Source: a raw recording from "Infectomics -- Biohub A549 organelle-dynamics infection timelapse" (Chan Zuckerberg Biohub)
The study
Live A549 human lung adenocarcinoma cells carrying a fluorescent organelle reporter were imaged in 3D over time on Mantis, a label-free and light-sheet microscope. For this marker the archive lists uninfected control (12 fields, wells B1 and B4) and dengue virus at MOI 5 (12 fields, wells B2 and C4).

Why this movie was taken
It is one of the uninfected control fields, with no virus or vehicle added, for comparison with dengue fields. It was not chosen for any event. Top panel: green = TOMM20 (mitochondria), magenta = mCherry viral infection sensor. From general knowledge, not the record, such sensors are anchored in the endoplasmic reticulum and move into the nucleus when cut by viral protease. Bottom panel: label-free phase of the same field, one plane. 0.178 µm per pixel; 33 frames, 28.3 min apart, from 3.5 to 18.58 h after the other wells were infected (taking the archive's hours as the first frame). Fluorescence is a projection that may not span the whole cell depth, reduced in size, gamma 0.7, fixed contrast; the brightest parts can saturate. Bleaching, drift and focus are uncorrected. Fields of one well can overlap.

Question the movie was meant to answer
Without virus, do the mitochondria, the sensor's level and location, and the cells' shape and behaviour change over these hours, and if so how?

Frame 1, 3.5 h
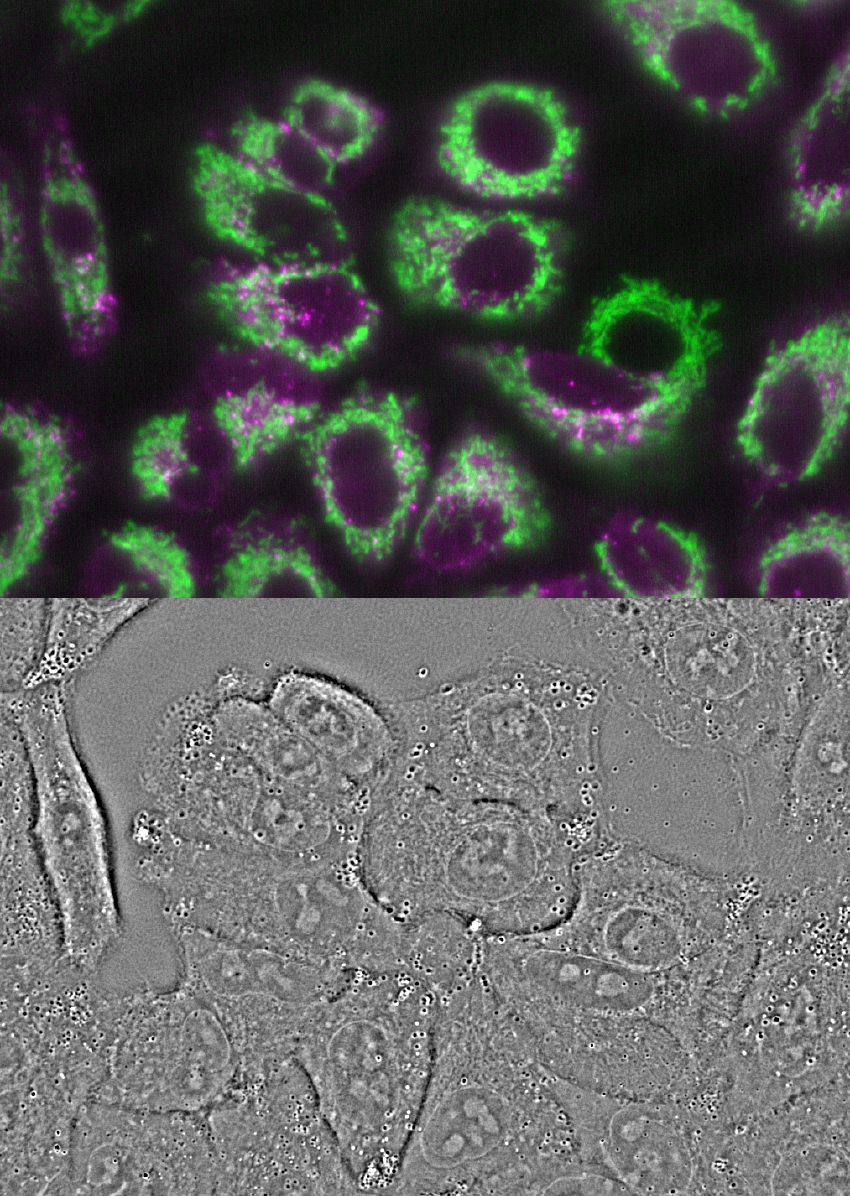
These are A549 cells, a lung adenocarcinoma line that grows as a flat, motile epithelial sheet. TOMM20, an import receptor of the mitochondrial outer membrane, outlines the organelles, which normally move on microtubules and constantly fuse and divide. The mCherry sensor is presumably held on the ER until a viral protease releases it to the nucleus. With no virus present, this field asks how much mitochondria, sensor and behaviour shift through growth, division and crowding alone.

At 3.5 h the cells look healthy and in interphase: phase shows intact nuclear outlines with distinct nucleoli, broad contacts between neighbours, and thin margins spreading beside open substrate. One narrow, spindle-shaped cell is less spread. Mitochondria form dense networks of short tubules and granules, encircling some nuclei and massed to one side of others, probably around the centrosome; a few long tubules cross one nucleus.

The sensor varies from cell to cell and is almost absent from one ring-shaped mitochondrial network's cell, probably reflecting unequal expression. Elsewhere it forms cytoplasmic puncta, possibly lysosomes holding acid-resistant mCherry, plus a faint haze over many nuclei. Since no virus was added, that haze is baseline, perhaps uncleaved leakage, free fragments or out-of-focus ER, so faint nuclear signal alone cannot indicate infection.

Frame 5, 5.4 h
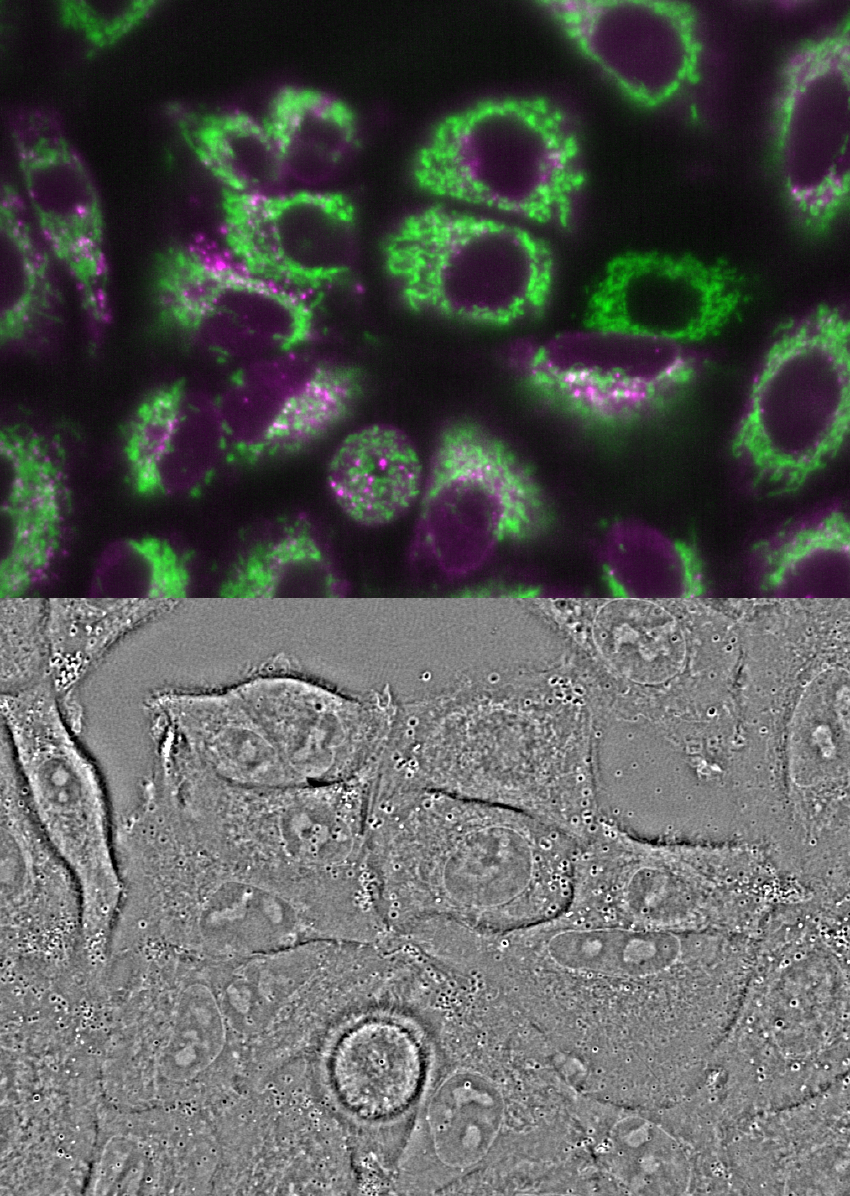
One cell low in the cluster has probably entered mitosis. It was already drawn in, with thick, dark phase edges, and kept its nucleus until 4.9 h; by 5.4 h, within one 28-minute interval, it is a smooth sphere with no visible nuclear outline. In other cells, CDK1 loosens substrate adhesions while actomyosin tension and osmotic pressure round the cell, and it activates Drp1 to fragment mitochondria. Here TOMM20 has changed from a perinuclear ring of tubules to short granules scattered across the cell, as expected once the nucleus breaks down and organelles spread for sharing between daughters. Sensor puncta persist among them. No blebbing argues against apoptosis, but chromosomes are not resolved, so separation into daughters would confirm it.

Neighbours stay spread, with largely networked mitochondria. Most have clear nucleoli, but the upper cell of the central stacked pair has lost them inside a faint nuclear outline, so it may be preparing for mitosis while still flat. The upper pair extends a pointed margin over open substrate, showing continued motility. The sensor-poor cell stays sensor-poor, supporting a stable expression difference.

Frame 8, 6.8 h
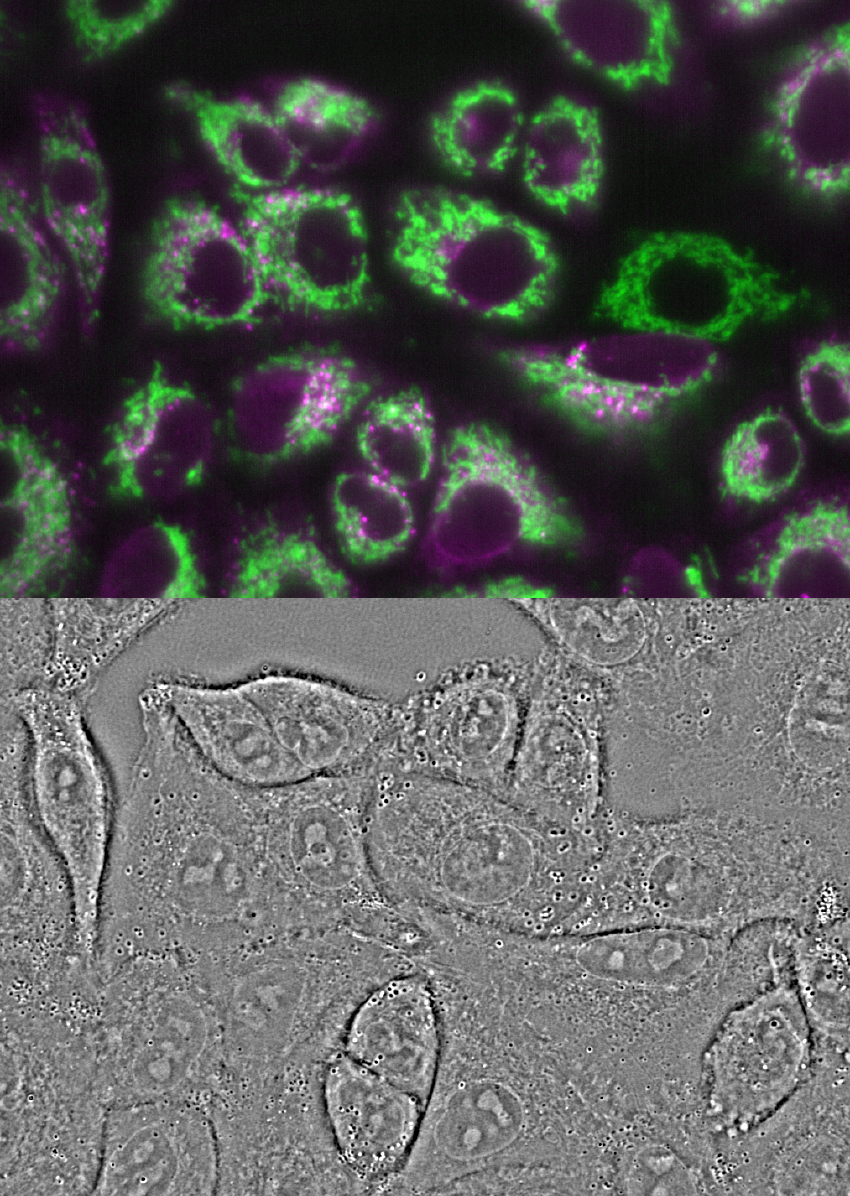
Three cells have divided, confirming that the sphere at 5.4 h was mitotic. It had split by 5.9 h. By then two others, the upper cell of the central stacked pair and one at the cluster's edge near the sensor-poor cell, had gone from spread to round, and both were paired daughters by 6.3 h. Thus rounding and cleavage take under an hour, presumably through an actomyosin ring. The upper cell blebs around its margin while round, and one daughter keeps blebs at 6.8 h, so blebbing accompanies a successful division here. Respreading is slower: at 6.8 h daughters remain compact, though several have nuclear outlines again.

TOMM20 follows the cycle: networks become scattered granules at rounding, both daughters inherit them, then short tubules encircle the new nuclei, probably as Drp1 activity falls and fusion and microtubule transport resume.

Sensor puncta gather into bright clumps in new daughters, then loosen within one or two frames. This probably reflects lysosomes or other membranes collecting near centrosomes. Without virus, such central brightening can accompany division, so it need not mean sensor cleavage. Non-dividing neighbours keep their networks and nuclear haze.

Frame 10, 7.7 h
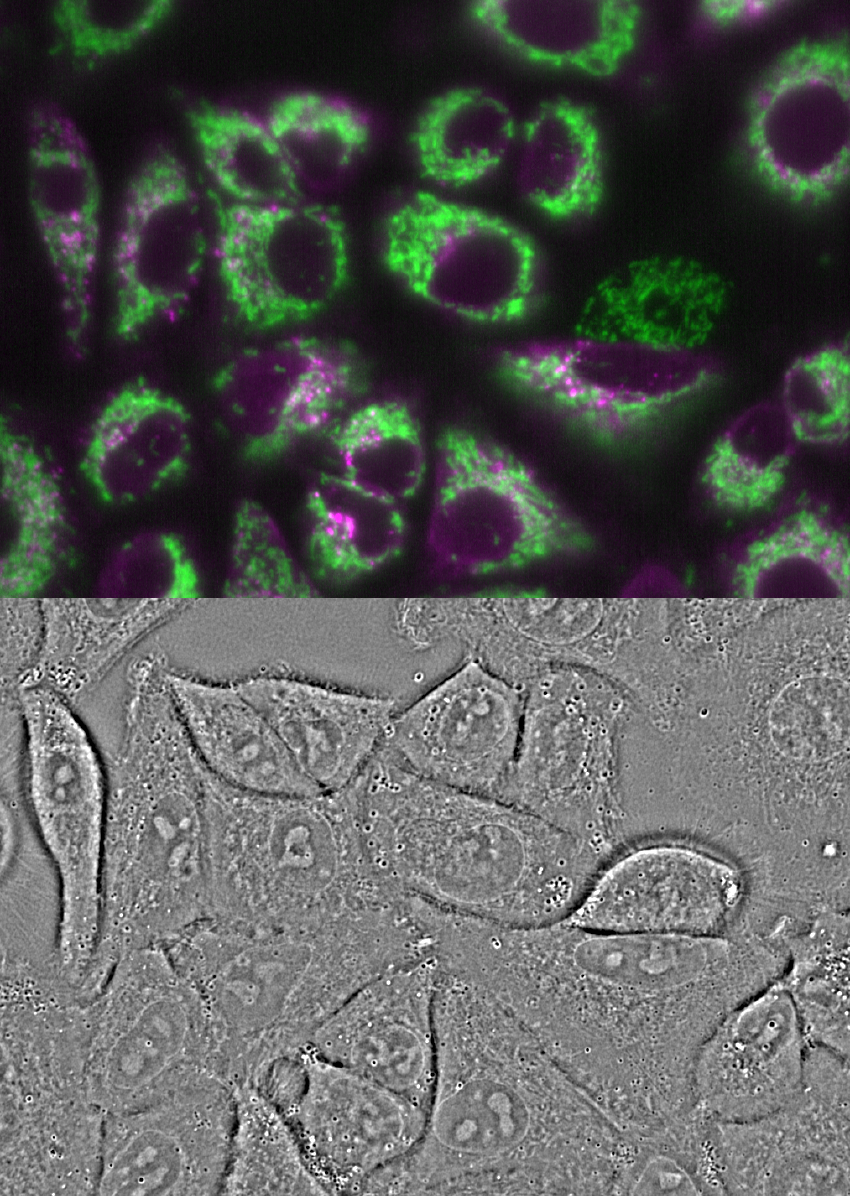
The sensor-poor cell is probably entering mitosis. At 7.3 h it was still spread, with a clear nucleus inside a mitochondrial network. By 7.7 h it has pulled its margins into a thick-edged dome with a fine fringe, perhaps retraction fibres still holding it to the substrate. TOMM20 now marks short curved tubules crowding in on the former nuclear space, less fragmented than the separate granules of the sphere at 5.4 h. This may be partial Drp1-driven fission, or an earlier mitotic stage, though chromosomes are not resolved. Its lack of sensor signal had no obvious effect on this switch.

A second cell, partly out of view below the low pair, probably follows: its broad margin has become a thick-edged peak, and mitochondrial granules cover the area in view where a perinuclear arc lay at 7.3 h.

Daughters from the earlier divisions are becoming angular cells with clear nucleoli, some flat and some still thick-edged, presumably as adhesions and the interphase cytoskeleton re-form. Their mitochondria shift from near-even rings toward one side of the nucleus, perhaps following centrosomal microtubules.

Sensor puncta cluster again beside the nucleus of the low pair's lower daughter, nearly two hours after cleavage, without filling it, so clumping is not confined to the first frames after division.

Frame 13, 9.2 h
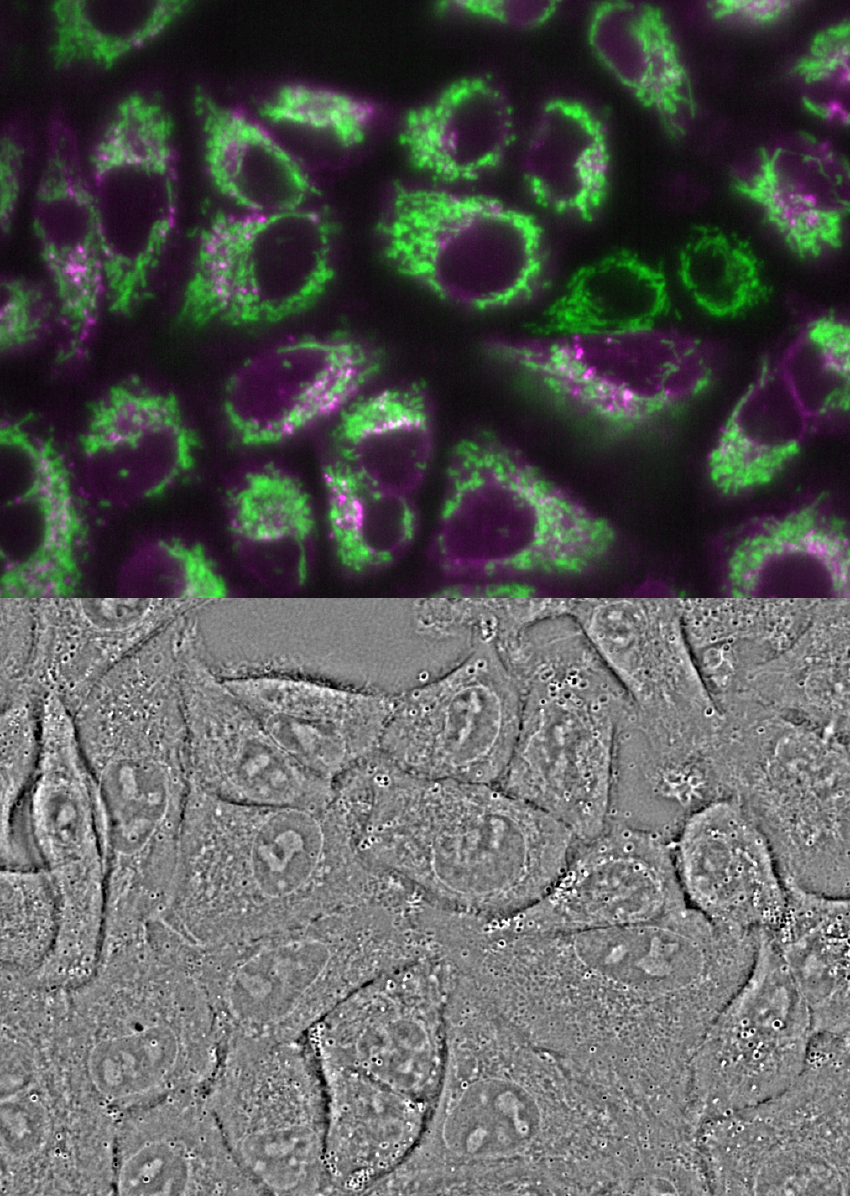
Several cells divide close together. The sensor-poor cell was two compact, thick-edged daughters by 8.2 h, within about 28 minutes of the dome stage. Both stay almost free of sensor, so low expression passes through division, probably as a weak or silenced transgene rather than a passing dip. Their mitochondria are already short tubules at 8.2 h and encircle a nuclear space by 8.7 h. By 9.2 h both have visible nuclei; one has flattened against its neighbour, its mitochondria following its pointed margin, while the other remains thicker-edged.

Three cells partly out of view probably divided too. The upper-edge cell drew in by 8.2 h and was two compact cells by 8.7 h. At the edge beyond the bare gap, a large cell lost its nuclear outline at 8.2 h while still broad; diffuse sensor and mitochondria entered the former nuclear space, as expected when the envelope breaks down. Separate blebbing bodies lay there at 8.7 h and a flattening cell with a nucleus at 9.2 h, so this was mitotic mixing, not lasting nuclear sensor. The cell below the low pair was compact at 8.2 h and had a nucleus by 8.7 h.

In the earlier low pair, perinuclear sensor clumps were strongest around 8.2 h and have loosened without filling either nucleus.

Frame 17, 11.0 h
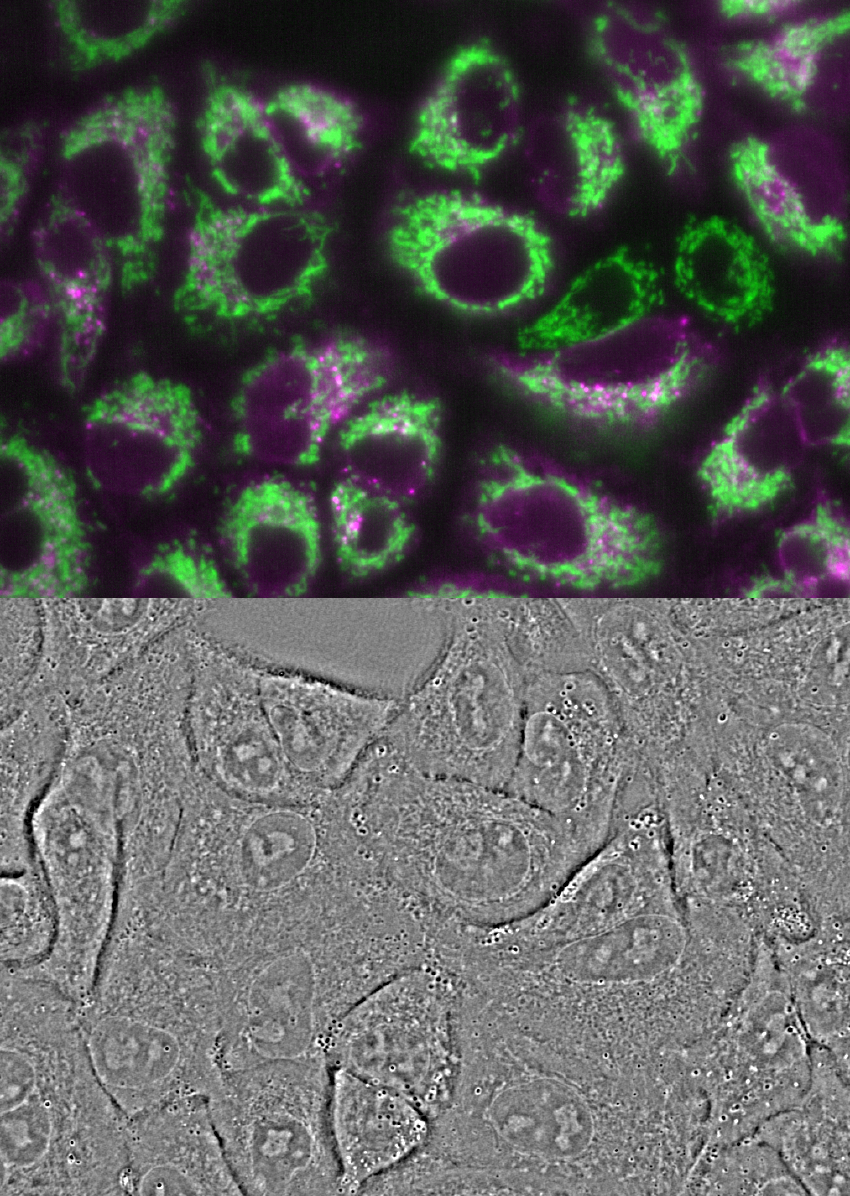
The field has shifted from dividing to spreading and packing. The sensor-poor daughter that was still thick-edged at 9.2 h is flat by 10.1 h, and the bare patch beside it has largely closed, probably as actin-driven margins regain adhesion. Its sister stays elongated, its mitochondria reaching into the tapered end. Both remain sensor-poor. The long spindle-shaped cell also broadens after 10.1 h. The earlier low pair, by contrast, is still thick about five hours after cleavage, so respreading time varies widely, perhaps because neighbours leave little free substrate.

Mitochondria remain tubular networks but change position. The sensor-rich cell below the sensor-poor pair began the movie with a crescent on one side of its nucleus; thin tubules strayed across the nuclear area from about 7.7 to 9.2 h, and by 10.1 h the crescent is clean again, with sensor puncta among the mitochondria. The nucleus stayed intact throughout, so this is interphase transport returning to a preferred side. Sensor also clusters beside the spindle cell's nucleus without a visible division, so clumping alone does not mark recent mitosis.

One cell, partly out of view at the lower edge, probably rounded and divided around 10.1 h. No interior cell shows new nuclear sensor filling.

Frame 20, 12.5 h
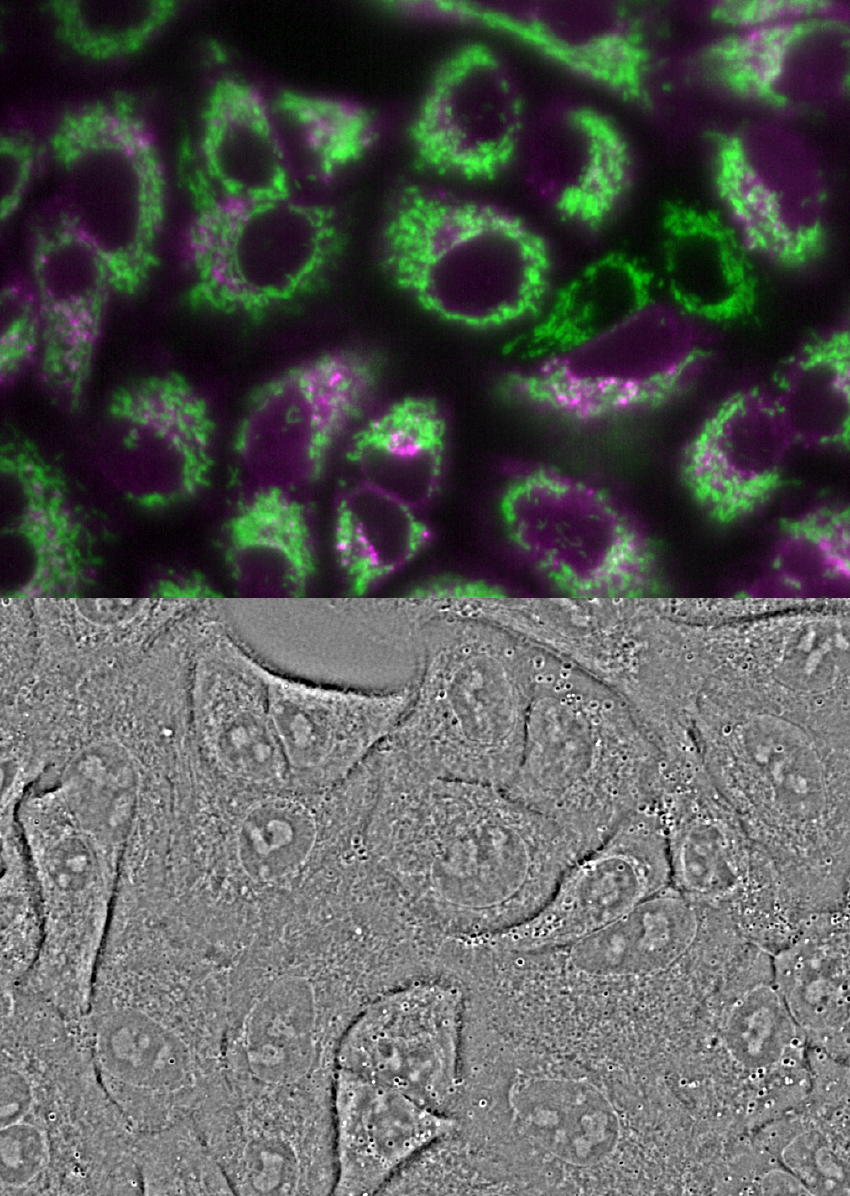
The sheet is still rearranging, with no clear division in view. Near the bare gap, a cell that was compact and thick-edged at 11.0 h flattens by 12.0 h, while its upper neighbour shifts away and stretches along the new border. By 12.5 h that neighbour's mitochondria form a long trail, probably drawn out along microtubules as the cell elongates. Spreading therefore seems to depend partly on neighbours yielding space.

The earlier low pair remains thick-edged. In its upper daughter, sensor puncta gather from 11.5 h into a tight cluster at the nuclear edge, beneath a cap of mitochondria, with no nuclear filling. This fits lysosomes or other membranes collecting near the centrosome, and shows clumping can recur more than six hours after cleavage.

In the large cell right of this pair, mitochondrial tubules increasingly cross the nuclear area by 12.5 h. Its nuclear outline and nucleoli persist, so they probably lie above or below an intact nucleus rather than signalling mitosis. The sensor-poor daughters stay sensor-poor.

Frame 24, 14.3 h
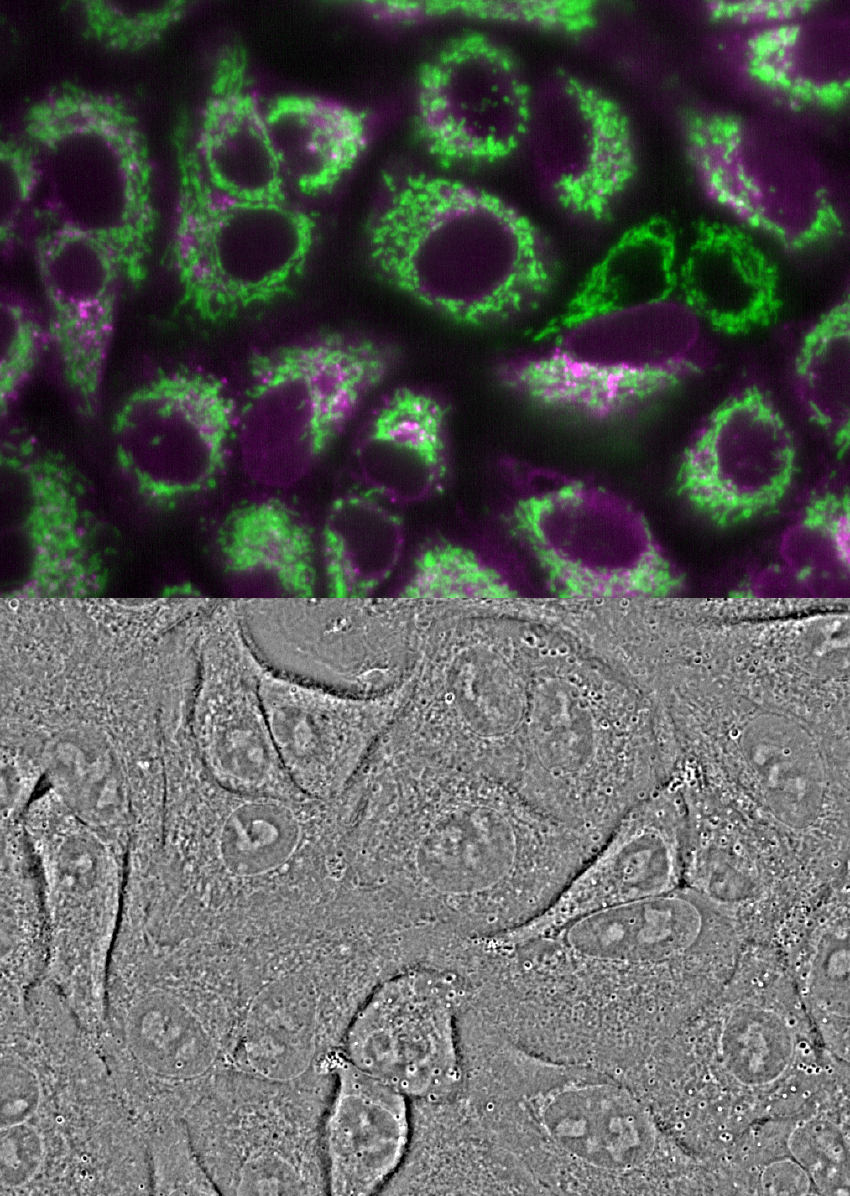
The sheet stays in interphase, with no rounding or cleavage in view, while its cells rearrange organelles within slowly changing outlines. Mitochondrial crescents can open into rings: in the left-hand cell beside the sensor-rich cell this happens by about 13.4 h, and in the cell right of centre it continues to 14.3 h. Both nuclei persist, so microtubule transport and changing cell shape probably reposition the network without mitosis. In the large cell right of the low pair, tubules over the nucleus largely clear by 13.9 h, supporting the view that they lay above or below an intact nucleus.

The low pair diverges. The lower daughter withdraws its pointed side margin by 12.9 h, and the sisters' broad contact narrows as its sensor clump disperses; the upper keeps its perinuclear cluster. Below the sensor-poor daughters, a long-spread cell gathers puncta beside its nucleus, most clearly at 14.3 h, without nuclear filling, so clustering again appears to be ordinary uninfected traffic. Both daughters remain sensor-poor.

